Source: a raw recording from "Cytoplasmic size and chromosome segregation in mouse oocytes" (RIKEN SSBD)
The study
The authors artificially decrease or increase the cytoplasm of mouse oocytes (halved or doubled, with controls filmed alongside) and test whether its volume affects the acentrosomal spindle and the chromosomes in meiosis.

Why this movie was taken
It is one of many recordings made to compare oocytes of different cytoplasmic size. Whether this oocyte is halved, doubled or control was not recorded, and neither was its stage at the first frame. Left panel: confocal fluorescence, a maximum projection of 11 planes 4 µm apart, so depth is lost. The archive names no markers: green (EGFP channel) is probably spindle microtubules and magenta (mCherry channel) probably chromosomes, both inferred. Right panel: transmitted light, middle plane only. The field is 53 µm wide (0.119 µm per pixel), so parts of the oocyte may lie outside it and neighbouring cells may enter it. 200 frames about 4.87 min apart, 0 to 968.7 min; 23 are missing and black. Whole-field jumps are probably the microscope re-centring on the chromosomes. Images are smoothed, with fixed contrast per channel and bleaching uncorrected. The movie was not selected for its content and may be uneventful.

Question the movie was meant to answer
How do the spindle and chromosomes behave over time in an oocyte of a given cytoplasmic size?

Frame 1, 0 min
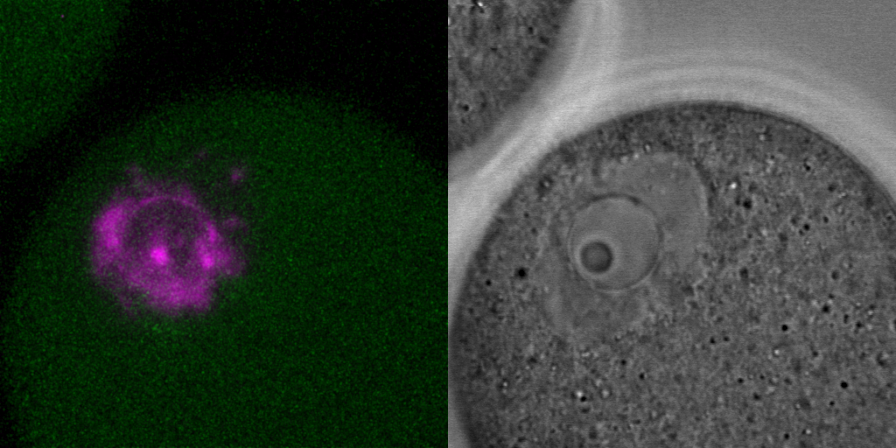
This is a mouse oocyte, probably still in prophase I arrest or just leaving it, since its nucleus (the germinal vesicle) remains recognisable and no spindle has formed. The smooth, granule-free area appears to be nucleoplasm. The sharp sphere inside it, about 11 µm across, is probably the large nucleolus, with a vacuole inside. The presumed chromosome marker fits this reading: chromatin rims the sphere and gathers in uneven, diffuse patches around it, with a few brighter foci but no separate condensed bivalents. A surrounded nucleolus is typical of fully grown oocytes. The nucleus has a lobed outline, which might mean its envelope is loosening, but one frame cannot show that.

The presumed tubulin signal is dim and spread through the cytoplasm, consistent with mostly unassembled subunits. Mouse oocytes lack centrioles. In other work, CDK1 activation triggers nuclear breakdown, then many microtubule-organising centres and chromatin-dependent nucleation build a barrel-shaped spindle that aligns bivalents and moves to the cortex for polar body extrusion.

The experiment asks whether cytoplasmic volume, which sets the supply and dilution of spindle and nuclear components, alters this process. The visible arc suggests a diameter near 55–60 µm, small for a full-sized oocyte and compatible with halving, but this is a guess from one plane.

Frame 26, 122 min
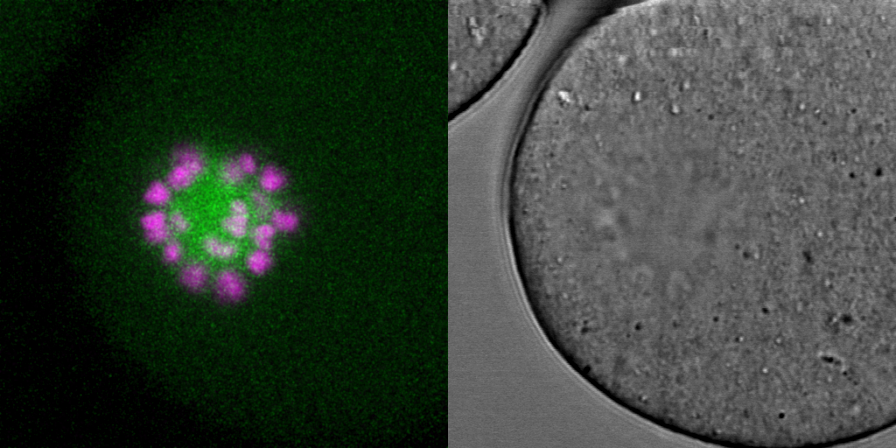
The oocyte has resumed meiosis I and reached prometaphase, with its chromosomes now spread around a growing ball of microtubules. Before nuclear breakdown, presumed tubulin gathers in one focus at the nuclear edge (5–10 min), then spreads over the nucleus by 24 min. This is probably a microtubule-organising centre being drawn out along the envelope, as dynein does in other mouse oocytes (PMC4501430). The nucleolus and the clear nuclear area persist at 34 min and are gone at 39 min, so germinal vesicle breakdown probably falls in that short window.

Chromatin then compacts quickly: ragged strands at 39 min become a few dense clumps by 49–58 min, and the tubulin signal, which had faded at breakdown, returns among and beside them by 49 min. From 83 to 102 min the clumps resolve into smaller bodies, probably single bivalents, which move outward as microtubules fill the centre. By 122 min they form a ring about 18 µm across, with some projected over the middle.

In other mouse oocytes, this "prometaphase belt" arises as microtubules and chromosome-arm forces push bivalents to the spindle surface before stable kinetochore attachment. No bipolar axis is visible, though an end-on spindle would look similar in projection.

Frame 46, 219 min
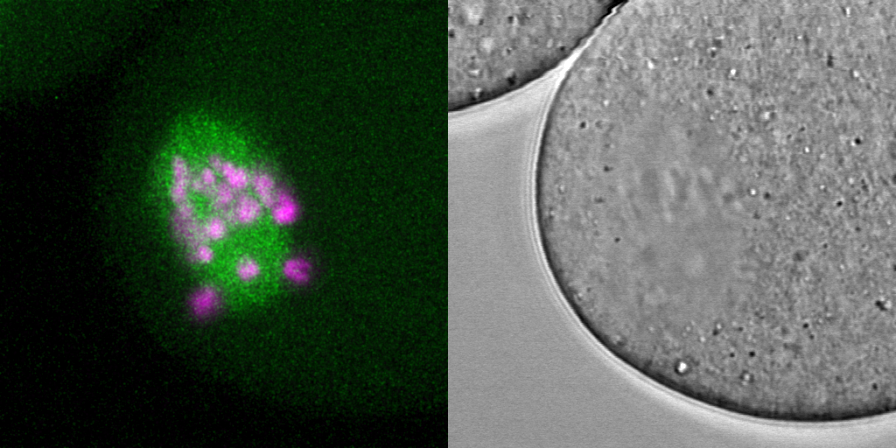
The oocyte is converting its microtubule ball into a bipolar spindle, and its bivalents are beginning to leave the prometaphase belt. Until 170 min they mainly shuffle around the ball. By 185 min some lie stretched on its flank, and by 219 min the presumed tubulin forms an elongated body about 24 µm long and 16 µm wide, roughly parallel to the nearest cortex. A formerly end-on spindle tipping over could contribute, but the bivalents also regroup, which favours real elongation.

In other mouse oocytes, kinesin-5 slides antiparallel microtubules apart while organising centres sort to the poles. Congression is incomplete here: most bivalents gather around mid-spindle, some drawn out along its axis, probably under tension from opposing kinetochore attachments. Three remain toward one end, two at its margins, probably still lacking stable bipolar attachment. Elongation thus precedes full alignment. The chromosome mass also lies slightly nearer the cortex, about 14 µm from it instead of 17 µm, which could be the start of migration, though projection makes this uncertain. No anaphase separation is visible.

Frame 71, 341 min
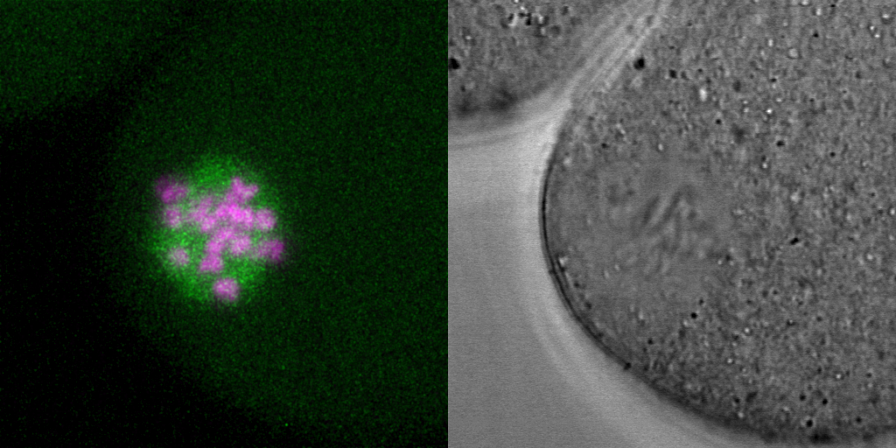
The oocyte is still in prometaphase I, gathering its bivalents toward mid-spindle without completing a plate. From 219 to 258 min the bivalents left behind near one end rejoin the main group, and by 282 min most form a broad band across a barrel about 21 µm long, with both ends largely chromosome-free. This fits congression by microtubule motors and repeated correction of kinetochore attachments, as known from other mouse oocytes.

By 302 min the presumed tubulin outline is nearly round, about 16–18 µm across, and stays so through 341 min with bivalents spread over it. The spindle has probably tipped toward an end-on view, since its width barely changes, but genuine shortening or unstable bipolarity is possible. Such tipping also makes the earlier preference for real elongation over rotation less secure.

A few bivalents persist at the spindle margin, probably still lacking stable attachment, although projection could exaggerate their scatter. The spindle has not clearly moved to the cortex, and neither anaphase nor a polar body is visible.

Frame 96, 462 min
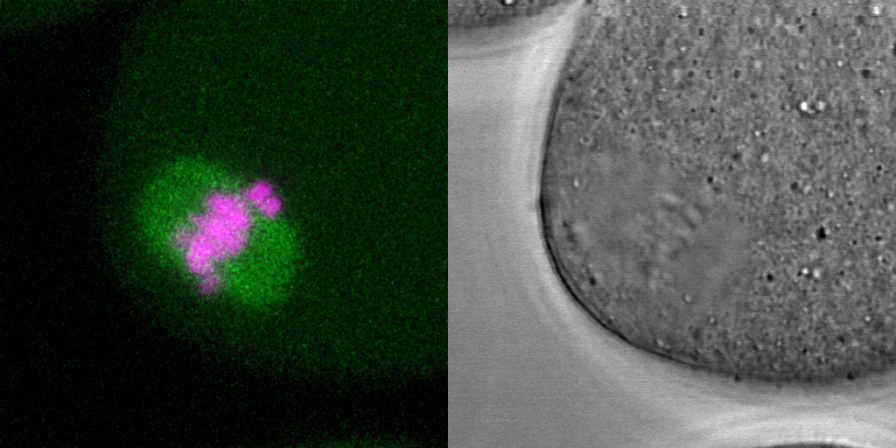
The oocyte has brought most bivalents to the spindle equator, entering a metaphase-I-like state without a tidy plate. By 360 min the presumed tubulin shows a barrel about 21 µm long, crossed by a chromosome band with both halves nearly clear. Because the bipolar shape returns within 19 min, the round outline noted at 341 min was probably mostly an end-on view rather than spindle collapse.

The spindle then changes orientation back and forth, and by 462 min it lies obliquely, one end about 5 µm from the nearest cortex. It was already off-centre, so directed migration is not evident; forces from cytoplasmic actin, or turning of the whole oocyte, could reorient it.

One or two bivalents repeatedly project beyond the band, probably as attachments are corrected. In other mouse oocytes, unattached kinetochores sustain the spindle checkpoint and delay APC/C-driven separation; no anaphase or polar body appears here. The oocyte's non-circular outline also weakens the earlier diameter and halving guess.

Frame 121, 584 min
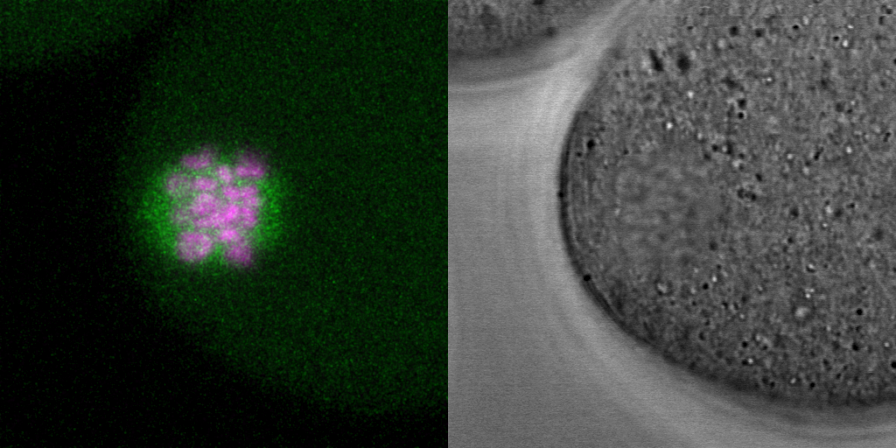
The oocyte remains in a metaphase-I-like state, holding its bivalents at the equator while the spindle changes orientation. At 501 and 526 min the presumed tubulin forms a barrel about 21–22 µm long, crossed by a ragged band. By 565 min its outline is rounder, about 17 µm across, and the band opens into a disc of at least 15 separate bodies, dimmer where they no longer overlap. The spindle has most likely tipped end-on again, since this recurs without collapse, though projection could hide shortening or early separation along the viewing axis.

The bivalents projecting sideways earlier, including the pair at 462 min, lie roughly along the plate, so they may be at its rim rather than misattached, as I suggested. Others still bulge toward a pole at 501–526 min, so alignment is probably imperfect.

About nine hours after nuclear breakdown, no polar body is visible. Cultured mouse oocytes often divide around now, so this alone does not prove checkpoint arrest.

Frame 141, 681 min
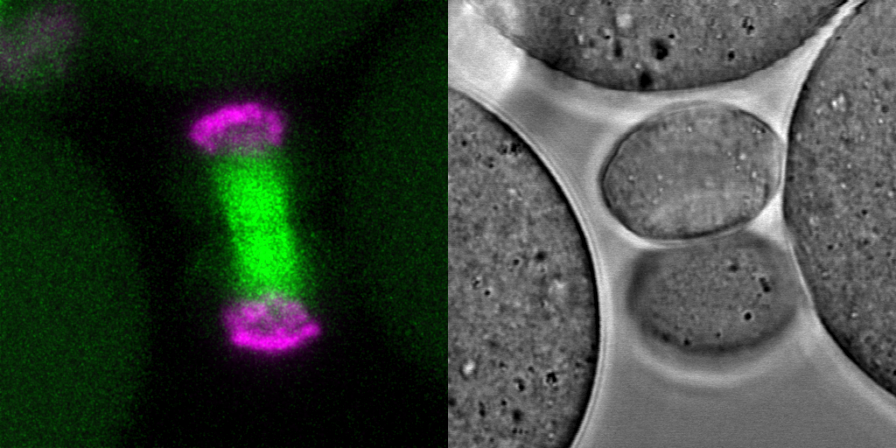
The oocyte has expelled its whole meiosis I spindle at about the time of anaphase, so both chromosome sets now lie in a small two-lobed cell beside it. At 594–604 min the spindle is still a barrel about 21 µm long inside the oocyte, crossed by a ragged plate, and at 623 min it lies end-on just beneath the cortex. One interval later, at 628 min, the same stretch of cortex carries a two-lobed protrusion that holds the chromosomes and presumed tubulin, with the same neighbouring cell alongside. Two chromosome groups can be told apart by 633 min, so cohesin cleavage by APC/C-activated separase probably began around then. This argues against lasting checkpoint arrest.

In other mouse oocytes, CDK1 inactivation at anaphase triggers actin polymerisation that drives the spindle into the cortex, usually pushing about half of it out (PMC6168559). In meiosis II, both chromosome sets can raise a cortical protrusion, one of which later collapses (PMC8448345). Here the push may have overshot, or both protrusions may have persisted, but actin is unlabelled.

By 681 min the sets are compact plates about 24 µm apart, joined by a dense presumed-tubulin midzone, in lobes of nearly equal size about 21 µm wide. The visible part of the large oocyte contains no chromosomes, though some of it lies outside the field.

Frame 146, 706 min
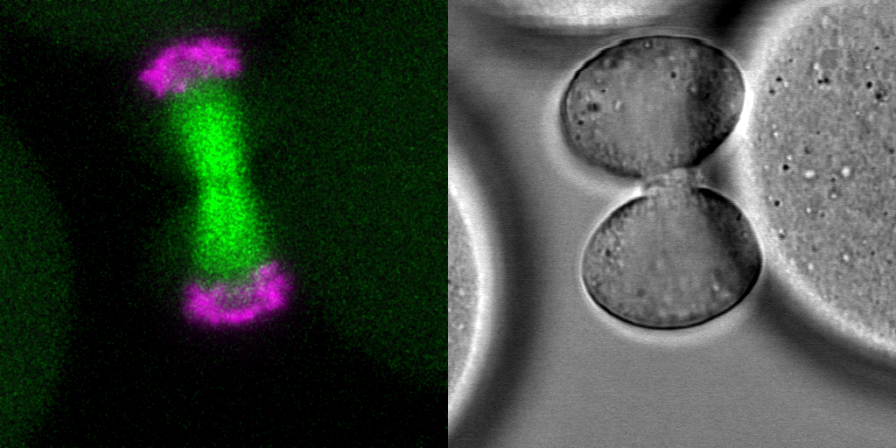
The small cell is carrying its symmetric division into late telophase. Its chromosome sets move from about 24 to 28 µm apart as the presumed-tubulin midzone narrows at its centre from roughly 8 to 6 µm. The midzone's hourglass shape and the slim bridge now joining two similar bodies, each about 21 by 17 µm, suggest that a contractile actomyosin ring is pinching the midzone while antiparallel microtubules slide apart. A dimmer line across the midzone from about 686 min may mark an overlap zone packed with proteins such as PRC1. Both plates stay compact, and the bridge is not yet severed.

The neighbouring large cells shift relative to the pair, with no connection visible, so the expelled body now behaves as a cell separate from its oocyte. It took only a small share of the oocyte's cytoplasm, so the spindle spans most of it. The furrow at mid-spindle therefore cuts the cell nearly in half, whereas in a usual polar body extrusion the same furrow would leave one set in the large oocyte.

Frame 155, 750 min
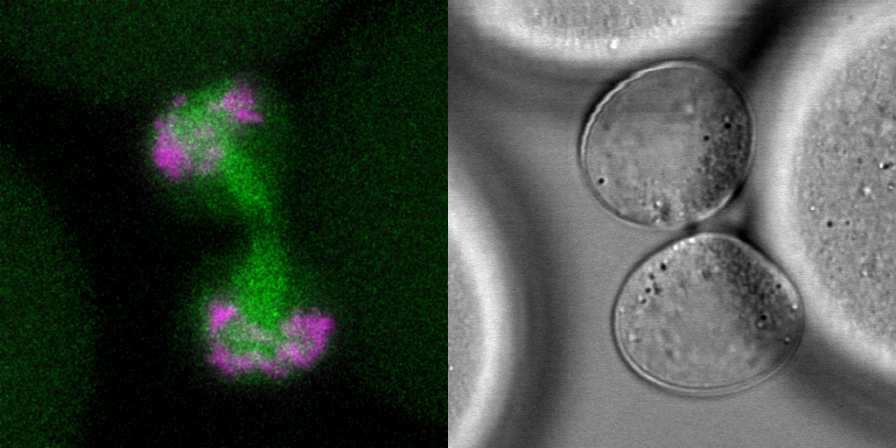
The small cell has pinched itself almost in two while both chromosome sets begin what looks like the passage to meiosis II. By 730 min the presumed-tubulin midzone has narrowed at its waist to about 3–4 µm and the sets are about 31 µm apart, so ring constriction and late spindle elongation probably continued. The sets then come back to about 26 µm by 750 min as the midzone bends and the two halves round up against each other, suggesting that pushing has ended. The midzone dims strongly while the neighbouring oocytes do not, which favours microtubule disassembly over bleaching. A faint strand still joins the halves, so abscission is not shown and the division remains reversible.

From 730 min each compact plate opens into a ring or cup, with presumed tubulin accumulating among the chromosomes. This is probably early meiosis II spindle assembly, although old spindle microtubules could overlap in projection. Chromatin stays condensed, as in other mouse oocytes, which skip nuclear re-formation here. Both equal-sized halves respond alike, and neither yet looks degenerate, although both left the oocyte as a polar body would.

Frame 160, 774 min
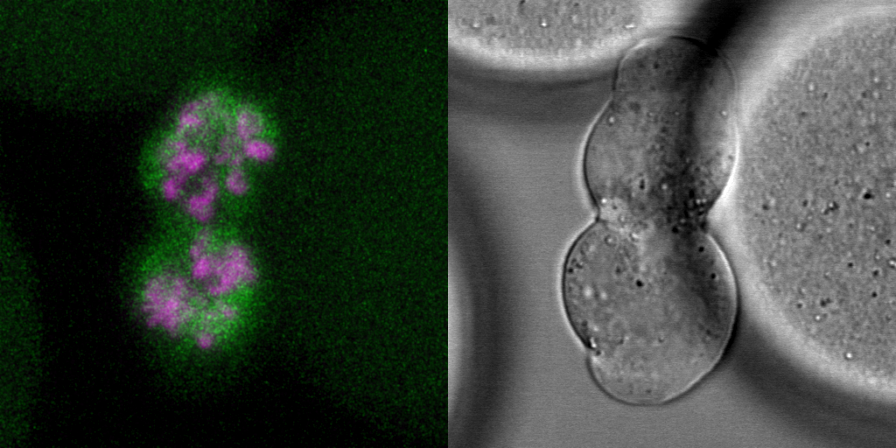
The cell is failing cytokinesis: its furrow is reopening, so its two halves are merging back into one cell. The connecting neck widens in every frame, from a barely visible bridge to about 6 µm by 759 min and 13 µm by 774 min, with granules crowding the opening. The presumed-tubulin midzone fades by about 764 min, as the neck widens. Antiparallel midzone microtubules normally sustain RhoA signalling and anchor the contractile ring, so their loss probably lets the furrow relax before abscission.

The chromosome sets draw together, from about 26 to 16 µm apart, and loosen into separate bodies within rounded microtubule masses, strengthening the case for early meiosis II spindle assembly. The lobes elongate, and by 774 min a bulge forms at each far end. Cortical contraction shifting toward the poles could squeeze these out, but this is a guess. Both chromosome sets now share cytoplasm, so their spindles could interact.

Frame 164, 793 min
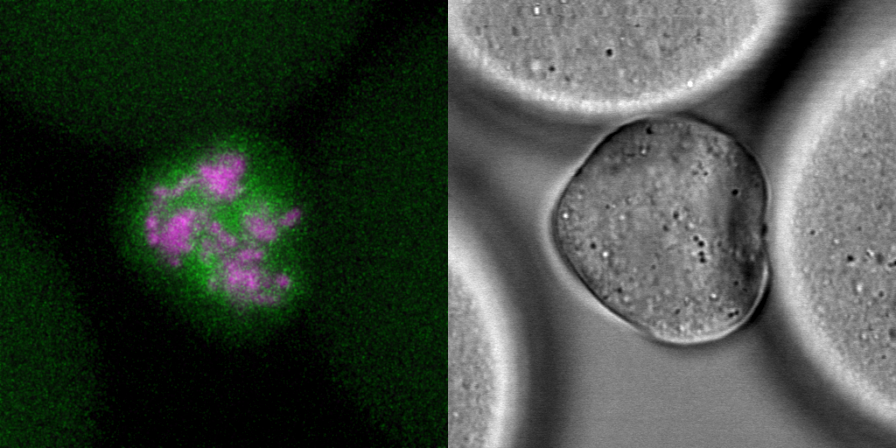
The cell has undone its division: the furrow disappears, the two lobes become one rounded cell about 26 µm across, and both chromosome sets now share one cytoplasm. The opening between the lobes widens from 13 to about 17 µm by 779 min, and only shallow notches remain at 784 min. Cortical tension, no longer opposed by a contractile ring, probably drives the rounding. The polar bulges shrink by 779 min and are gone by 784 min, so they were transient, bleb-like protrusions.

By 784 min the two presumed-tubulin masses have joined into one, with chromosomes crossing the former gap. At 789–793 min clustered chromosomes lie around and across a microtubule-rich centre, spanning about 18 µm, much like the belt at 122 min. The microtubules are therefore probably building one shared meiosis II spindle, although two overlapping arrays could look alike in projection. No bipolar axis or plate is visible. If all chromosomes from both sets are retained, the failed cytokinesis has cancelled meiosis I's ploidy reduction.

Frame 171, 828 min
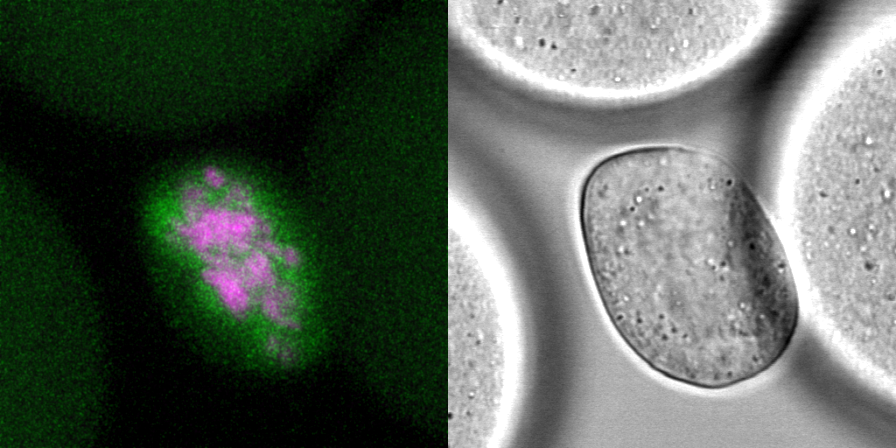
The merged cell has not settled into a round shape or a bipolar meiosis II spindle; its cortex keeps deforming while its chromosomes stay condensed and unaligned. The cell is oval by 803 min, grows a blunt protrusion by 818 min, is notched at 823 min, then is a smoother oval of about 32 by 21 µm at 828 min. The rounding at 793 min was therefore brief. Uneven actomyosin tension probably drives these changes, with rolling between the neighbouring oocytes contributing.

From 803 min the chromosomes lose their open, ring-like arrangement and occupy the middle, while the presumed tubulin lies around them, brightest near one end at 828 min. The belt comparison was thus premature: a tilted ring could look similar, but no stable belt, plate or paired poles appears. The irregular chromosome mass broadly follows the cell's long axis, suggesting that cell shape or turning affects its layout. A small, dim body trails at one end, probably poorly captured by microtubules. One shared spindle remains unproven.

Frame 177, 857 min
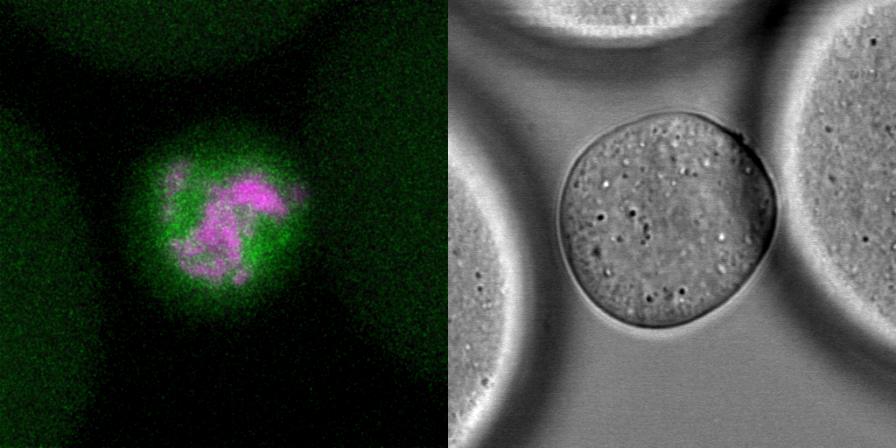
The merged cell is rounding up again while its condensed chromosomes remain poorly organised, so the shape instability noted at 828 min has eased. The outline goes from an oval of about 32 by 21 µm to nearly circular, about 27 µm across, by 842 min, and stays round at 857 min. An elongated cell turned end-on should look only about 21 µm across, so real rounding is likely, probably through more even cortical tension.

The chromosome mass shortens with the cell, from about 24 to 19 µm by 842 min, which supports the idea that cell shape helps set its layout. By 857 min it forms a bent band, with a dimmer group apart near the cortex. Presumed tubulin flanks the band on both sides from 837 min and fills the gap to the stray group. This could be a disordered plate in a broad meiosis II spindle, but no focused poles show, and two interacting arrays remain possible. No chromatid separation is evident.

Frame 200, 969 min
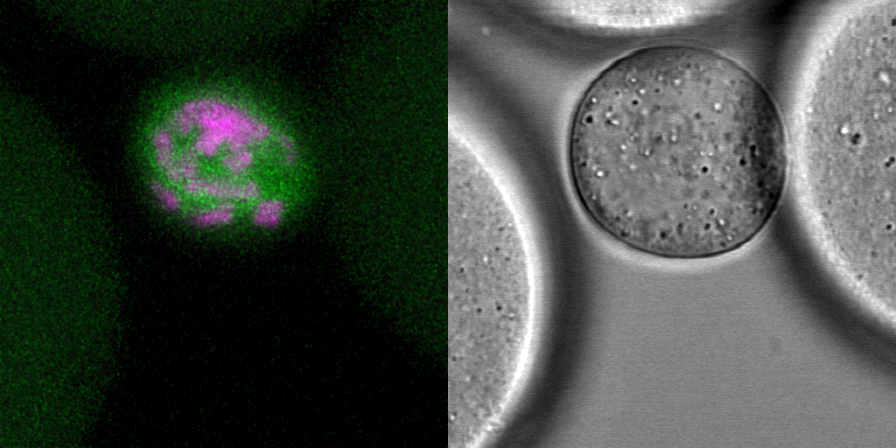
The merged cell ends the recording in a prolonged prometaphase-like state, with its chromosomes still condensed but no stable metaphase II plate. The bent band at 857 min was not a lasting plate: by 876 min most chromosomes sit in a dense cluster at one side, with separate bodies toward the opposite cortex, and from 896 min they are repeatedly redistributed. By 969 min they form arcs and isolated clumps over and around a rounded presumed-tubulin mass, about 18 by 16 µm.

The microtubules probably move chromosomes without sorting into two stable poles, perhaps because two meiosis I sets and two arrays share one small cytoplasm. Rotation and projection contribute to the changing layout, but scatter persists while the cell stays about 25–28 µm across, so deformation alone cannot explain it. Persistent condensation suggests CDK1 remains active, as in Emi2-maintained metaphase II arrest of other mouse oocytes. No second anaphase, new furrow or clear nuclear re-formation is visible.

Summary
A mouse oocyte builds its spindle without centrioles, and the balance of microtubule and motor forces arranges its bivalents. The oocyte began at the germinal vesicle stage, with a presumed organising centre at its nuclear edge from 5 min, and lost its nucleolus between 34 and 39 min, probably at nuclear breakdown. Its chromatin compacted, and by 122 min bivalents ringed a ball of presumed microtubules. The ball became a barrel by 219 min; most bivalents reached the equator by 360 min, without a tidy plate. The spindle kept changing orientation and drifted modestly toward the cortex.

Between 623 and 628 min the oocyte expelled the whole spindle in a two-lobed protrusion, and by 633 min two chromosome groups showed that anaphase I was under way. The expelled small cell pinched almost equally (706 min), but its furrow reopened from about 750 min and both chromosome sets shared one cytoplasm by 784–793 min. The merged cell's chromosomes stayed condensed and disordered around microtubules until 969 min.

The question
The movie answers partly. In the large oocyte, the chromosomes pass from belt (122 min) through elongating spindle (219 min) to imperfect alignment in a barrel 21–22 µm long (360–526 min). The round outline at 341 min was probably an end-on view. Chromosome separation follows about ten hours after nuclear breakdown and coincides with expulsion of the spindle. In the expelled cell, the sets separate to 31 µm (730 min), reunite (793 min) and never form a stable plate (to 969 min). The movie cannot show an effect of cytoplasmic volume: treatment is unrecorded, the oocyte's full size is unseen, and there is no matched control. After 628 min the oocyte's visible part holds no chromosomes, but some of it lies outside the field.

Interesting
1. The oocyte expelled both chromosome sets instead of one. Two other oocytes of this dataset kept one set inside. Anaphase actin pushes the spindle into the cortex in other mouse oocytes (PMC6168559), so an overshooting push, or two chromosome-induced protrusions that both persisted, could explain it. Expulsion is clear, the cause is not. Imaging actin, membrane and the whole oocyte in three dimensions, with spindle angle recorded at anaphase, would test both.

2. The furrow reopened as the midzone was lost. The midzone was already dim at 750 min and the neck widened by 759 min, so lost midzone support could have caused regression. Regression is clear, the cause only moderately likely. Imaging RhoA activity and anillin, then severing midzones locally by laser, would test it.

3. After merging, the chromosomes remained scattered for about three hours. Two chromosome sets and two microtubule arrays may prevent stable bipolarity, though phototoxicity, scarce cytoplasm or poor health could too. Disorder is fairly certain, the explanation speculative. Fusing meiosis II fragments, with single-set controls of equal volume and labelled poles and kinetochores, would separate these effects.

